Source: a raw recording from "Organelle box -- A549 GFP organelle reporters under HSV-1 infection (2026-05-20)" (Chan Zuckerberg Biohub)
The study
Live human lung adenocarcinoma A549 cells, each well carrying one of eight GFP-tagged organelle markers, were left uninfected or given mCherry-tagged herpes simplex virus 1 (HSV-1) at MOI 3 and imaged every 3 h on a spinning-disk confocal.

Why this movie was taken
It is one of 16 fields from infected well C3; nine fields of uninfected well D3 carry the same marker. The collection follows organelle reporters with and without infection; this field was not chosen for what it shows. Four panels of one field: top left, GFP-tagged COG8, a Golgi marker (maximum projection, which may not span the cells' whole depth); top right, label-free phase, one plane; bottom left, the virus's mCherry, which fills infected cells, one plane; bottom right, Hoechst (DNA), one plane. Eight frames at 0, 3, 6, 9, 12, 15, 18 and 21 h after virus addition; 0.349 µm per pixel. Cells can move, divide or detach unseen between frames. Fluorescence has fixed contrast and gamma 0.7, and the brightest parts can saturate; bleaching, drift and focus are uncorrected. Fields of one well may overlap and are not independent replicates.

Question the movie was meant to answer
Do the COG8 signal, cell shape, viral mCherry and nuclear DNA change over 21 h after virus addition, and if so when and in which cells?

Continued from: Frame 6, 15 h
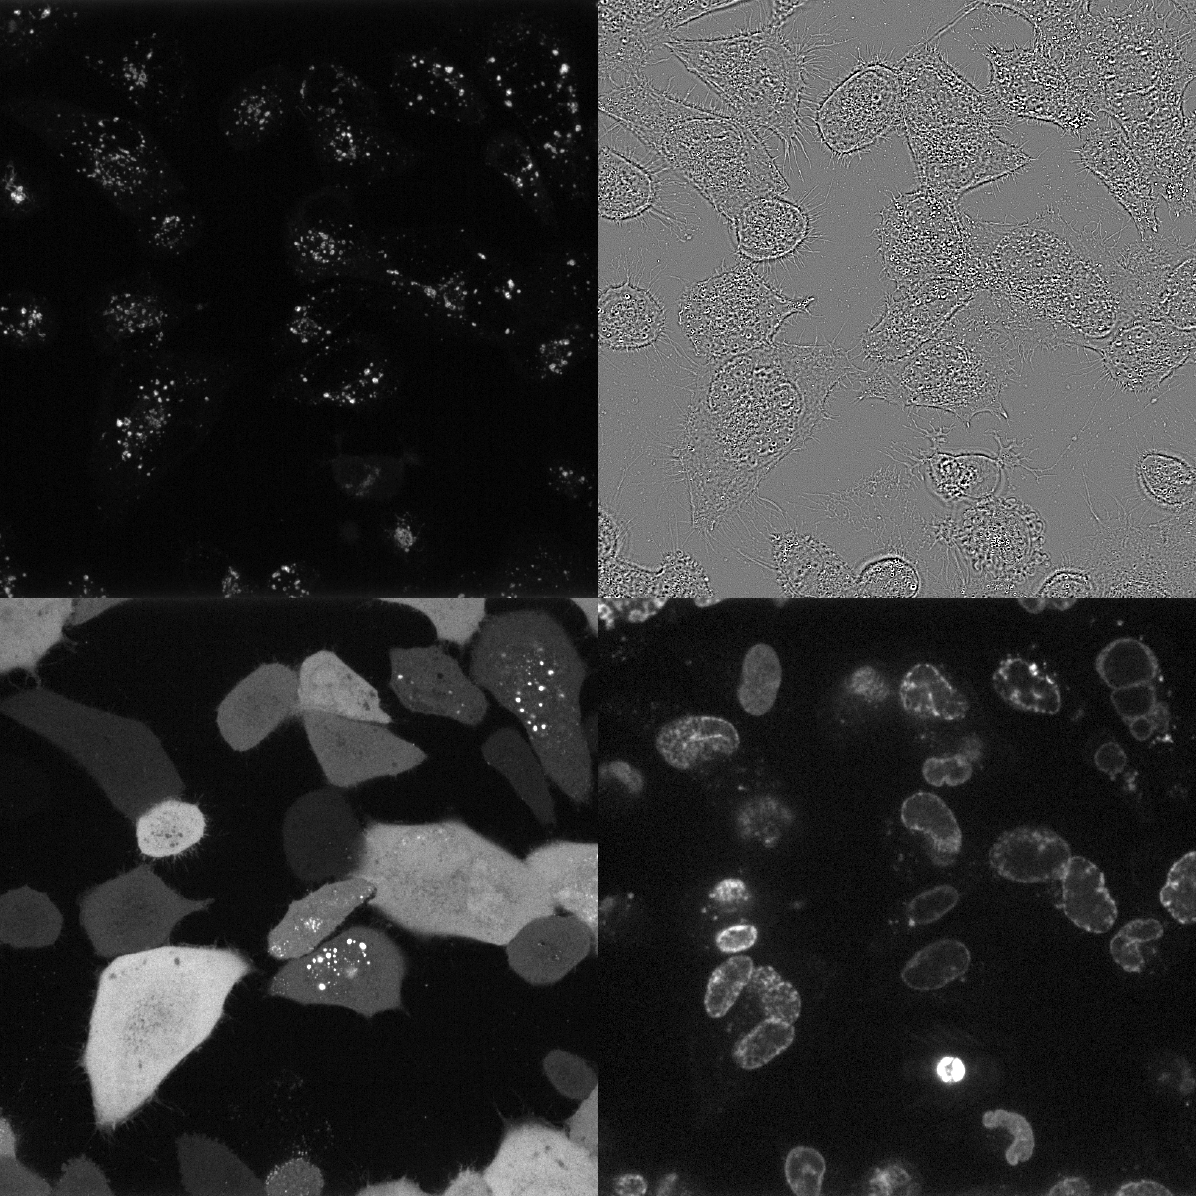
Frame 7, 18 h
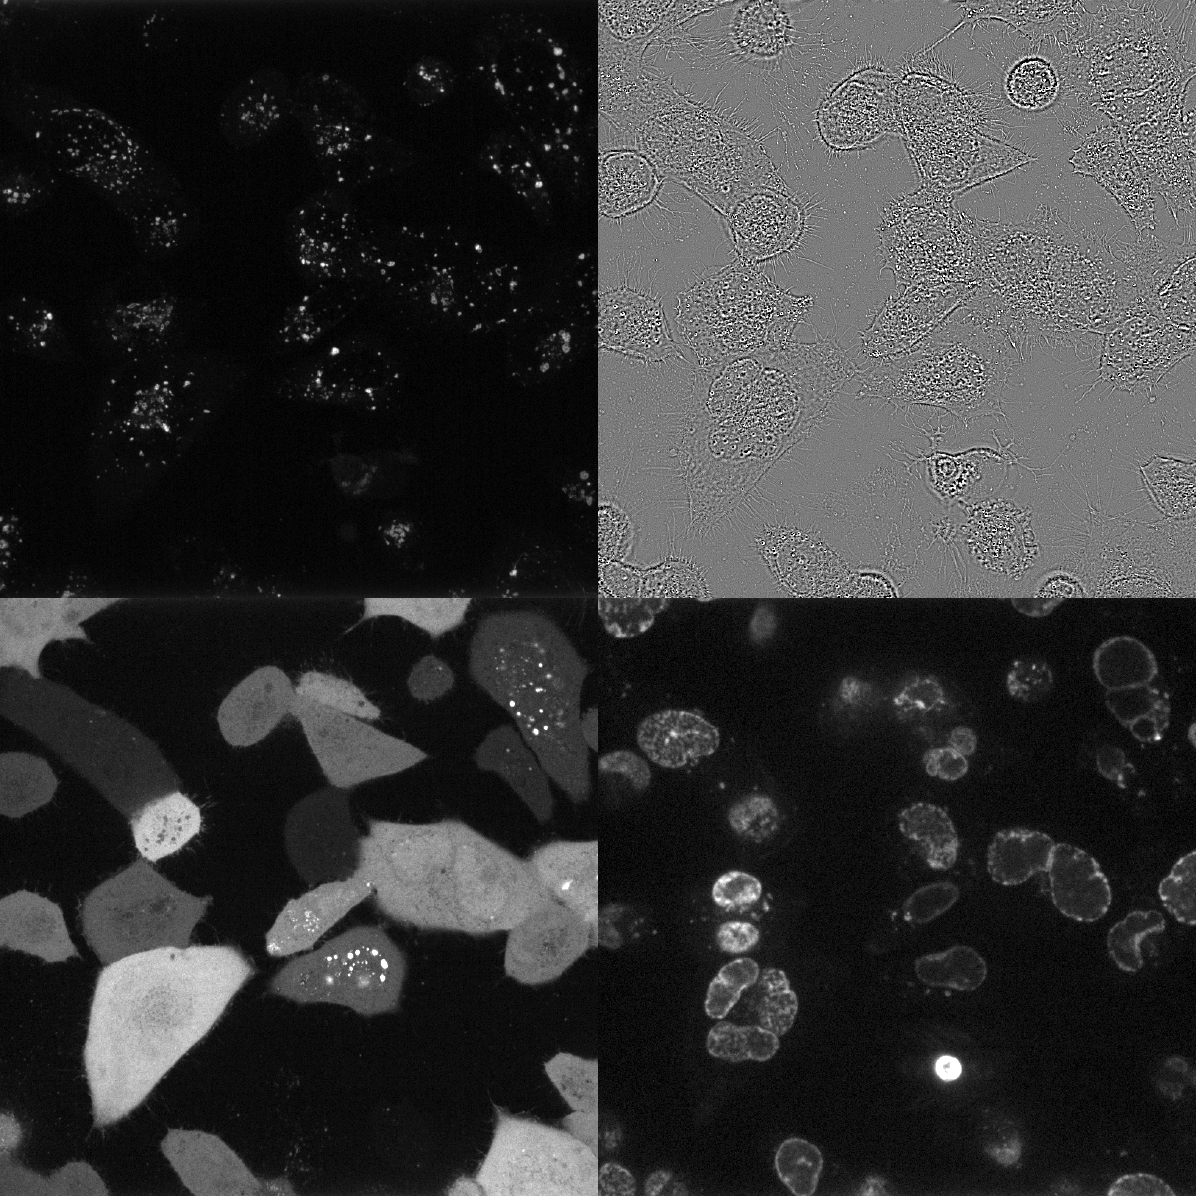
Between 15 and 18 h, late-infected cells catch up while some earlier ones lose their footing. The side cell that rounded with at most a trace of mCherry at 15 h is now clearly positive, and its tight COG8 cluster has loosened into puncta, so its ribbon held until about reporter onset. mCherry also climbs in other dim cells, including the neighbouring side cell, which partly respreads; the brightest early cells have levelled off below saturation.

An established infected cell collapses into a small sphere with a shrunken, patchy nucleus and crowded COG8 puncta, probably losing adhesion through viral cytoskeletal damage or dying. The smooth-nucleus cell also rounds but stays without clear mCherry, with sparse COG8 puncta, so early infection, mitosis or stress remain possible. The cell near the condensed one contracts and gains a trace of mCherry as its COG8, still grouped, breaks into puncta.

The bright body's two rimmed nuclei stay swollen and cleared, consistent with persistent replication compartments, while the trinucleate body's nuclei are patchier and more lobed. The condensed cell's body collapses further, supporting death without detectable viral expression.

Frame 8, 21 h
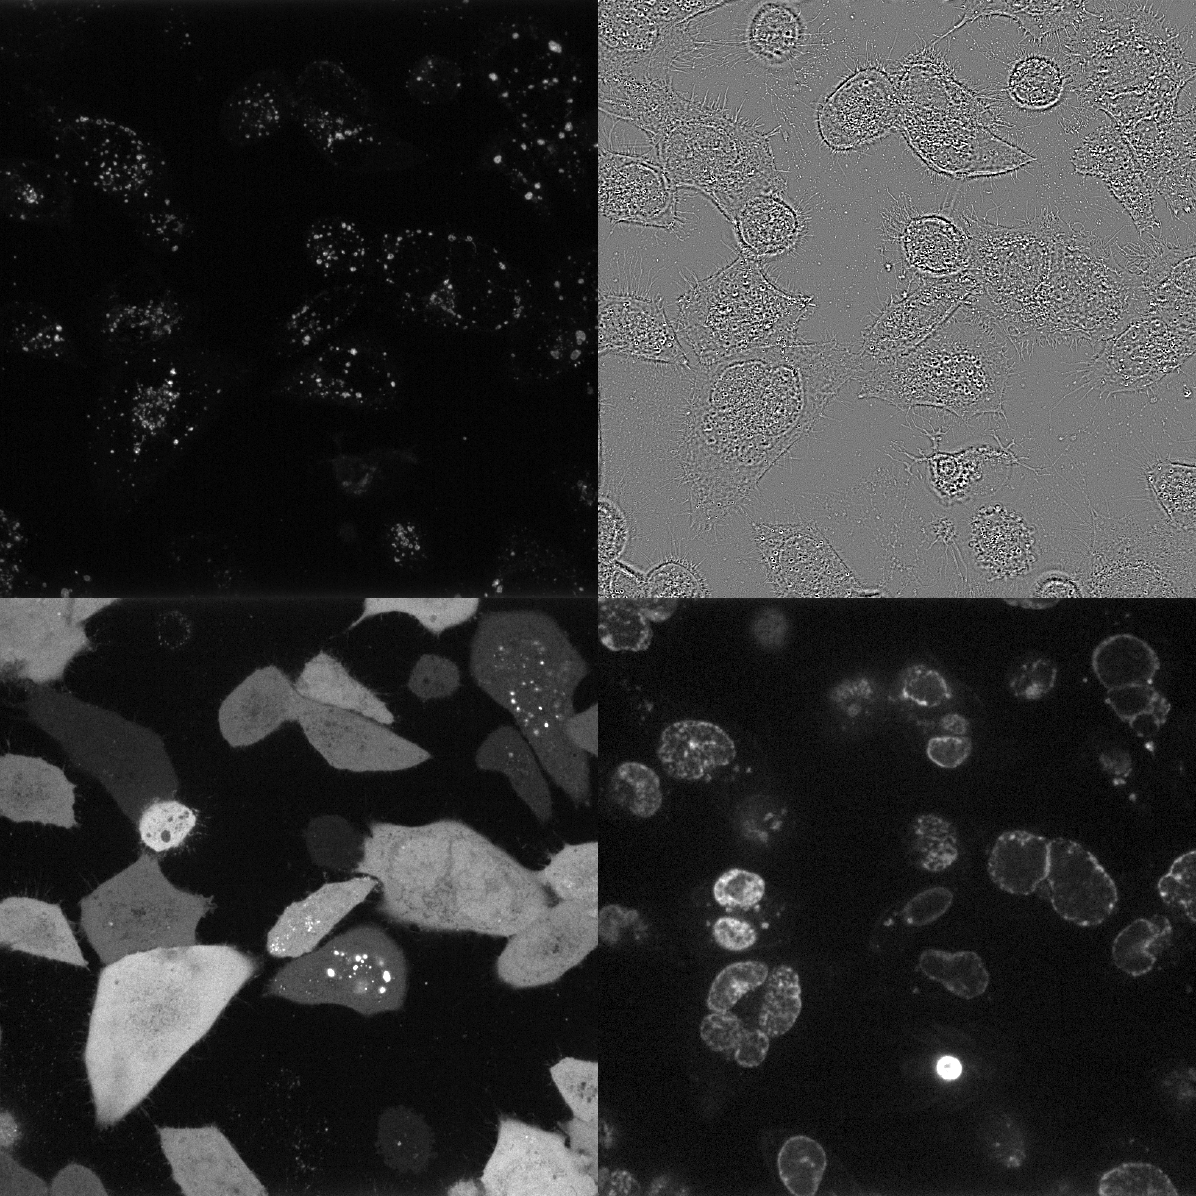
Between 18 and 21 h, infection takes hold in one of the last holdouts. The cell near the condensed one, with only a trace of mCherry at 18 h, now fills with diffuse mCherry about four times higher, and its grouped COG8 puncta spread apart. The late side cells still gain mCherry and respread, so late expression need not mean rounding.

Rounding instead continues cell by cell. The dim cell beside the large bright body pulls off its neighbours into a small sphere with crowded COG8 puncta and a patchy nucleus, and its sharp mCherry boundary argues against fusion. The small bright cell shrinks as its mCherry-excluding vacuoles enlarge, probably from endosomal swelling or injury. The rounded smooth-nucleus cell lacks diffuse mCherry and almost all COG8 signal; faint mCherry specks around it could be adsorbed virus or debris.

The large body's cleared nuclei remain swollen, with COG8 puncta around them and a small central group. The condensed cell blebs, still mCherry-negative. No compact ribbon clearly remains, whereas most cells in uninfected fields still hold one at 21 h, so the loss belongs to the infected well.

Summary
The Golgi in these A549 cells is a compact ribbon beside the nucleus, marked by COG8, while HSV-1 replicates in the nucleus and later needs host membranes for envelopment. At 0–3 h, ribbons were mostly compact, cells spread, and no mCherry was detectable. By 6 h many cells had retracted, at least five clearly expressed mCherry with traces in several more, and a few Golgis had broken up. Expression rose and spread through 9 h and filled most cells by 12 h, when COG8 was scattered into puncta almost everywhere. Nuclei meanwhile acquired bright DNA rims and cleared interiors, consistent with replication compartments displacing chromatin, and some enlarged, as known in HSV-1-infected Vero cells [PMC6832731]. From 15 to 21 h, late cells became positive and lost their ribbons, while some established cells collapsed into spheres and others stayed spread or respread. Staggered onset probably reflects unequal virus dose and cell state; later spread could explain the last cells. One cell apparently died without detectable mCherry, and one rounded cell at 6 h was probably mitotic.

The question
Largely answered. All four features change. mCherry is absent at 0–3 h, appears in a few cells at 6 h and most by 12 h, and reaches late cells at 15–21 h. The share of COG8 area in ribbon-sized pieces stays above 90% to 6 h, then falls to about 75% at 9 h, 40% at 12 h and 13% at 21 h; two side cells lost their ribbons around reporter onset. Retraction begins by 6 h, before most cells show mCherry; rounding continues to 21 h. Rimmed, cleared nuclei begin at 6 h and are common by 12–21 h. Three uninfected fields close their gaps, keep mostly compact ribbons (84% or more in large pieces) and show no mCherry, and a second infected field follows the same course, so the changes go with the infected well. Hoechst also dims far more here (to about a quarter) than in two measured uninfected fields (to just over half), so bleaching or dye loss explains only part. With one well per condition, no replicate well was compared; 3 h gaps hide event order, and focus still affects single nuclei.

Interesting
1. Golgi breakup does not scale with reporter level. At 6 h the large cell already had puncta with mCherry barely above background, while another equally faint cell kept its ribbon; at 9 h a much brighter body still held a cluster. The large cell later had a rimmed nucleus yet stayed among the dimmest at 21 h. In fibroblasts, fragmentation was a late stage, after late viral protein appeared [PMC7948757]; the large cell may express reporter poorly, or early viral proteins may suffice. The mismatch is clear, the cause uncertain. Test with ICP4/ICP8 staining, faster imaging and a viral DNA polymerase inhibitor.

2. Multinucleate bodies were among the early positive cells and became evenly bright, with abutting nuclei, and in one the nuclei swelled from about 600 to 1,000 µm² of combined section between 6 and 21 h. Other touching cells kept sharp mCherry boundaries. Nuclei 24–28 µm apart at 3 h abutted at 6 h, and separate COG8 clusters gathered into one. Selective fusion is possible, with moderate confidence, because overlap or lobed nuclei could mimic it. Test with a membrane marker, mixed two-label cells and fusion-blocking antibody to gB or gH/gL.

3. mCherry puncta enlarged mainly from 12 to 18 h in some cells but not in others equally positive, and did not coincide with COG8. mCherry fluorescence persists in lysosomes [PMC3931630], so they could be autolysosomes. The growth is clear, the identity a guess. Test with LAMP1, LC3 and bafilomycin.

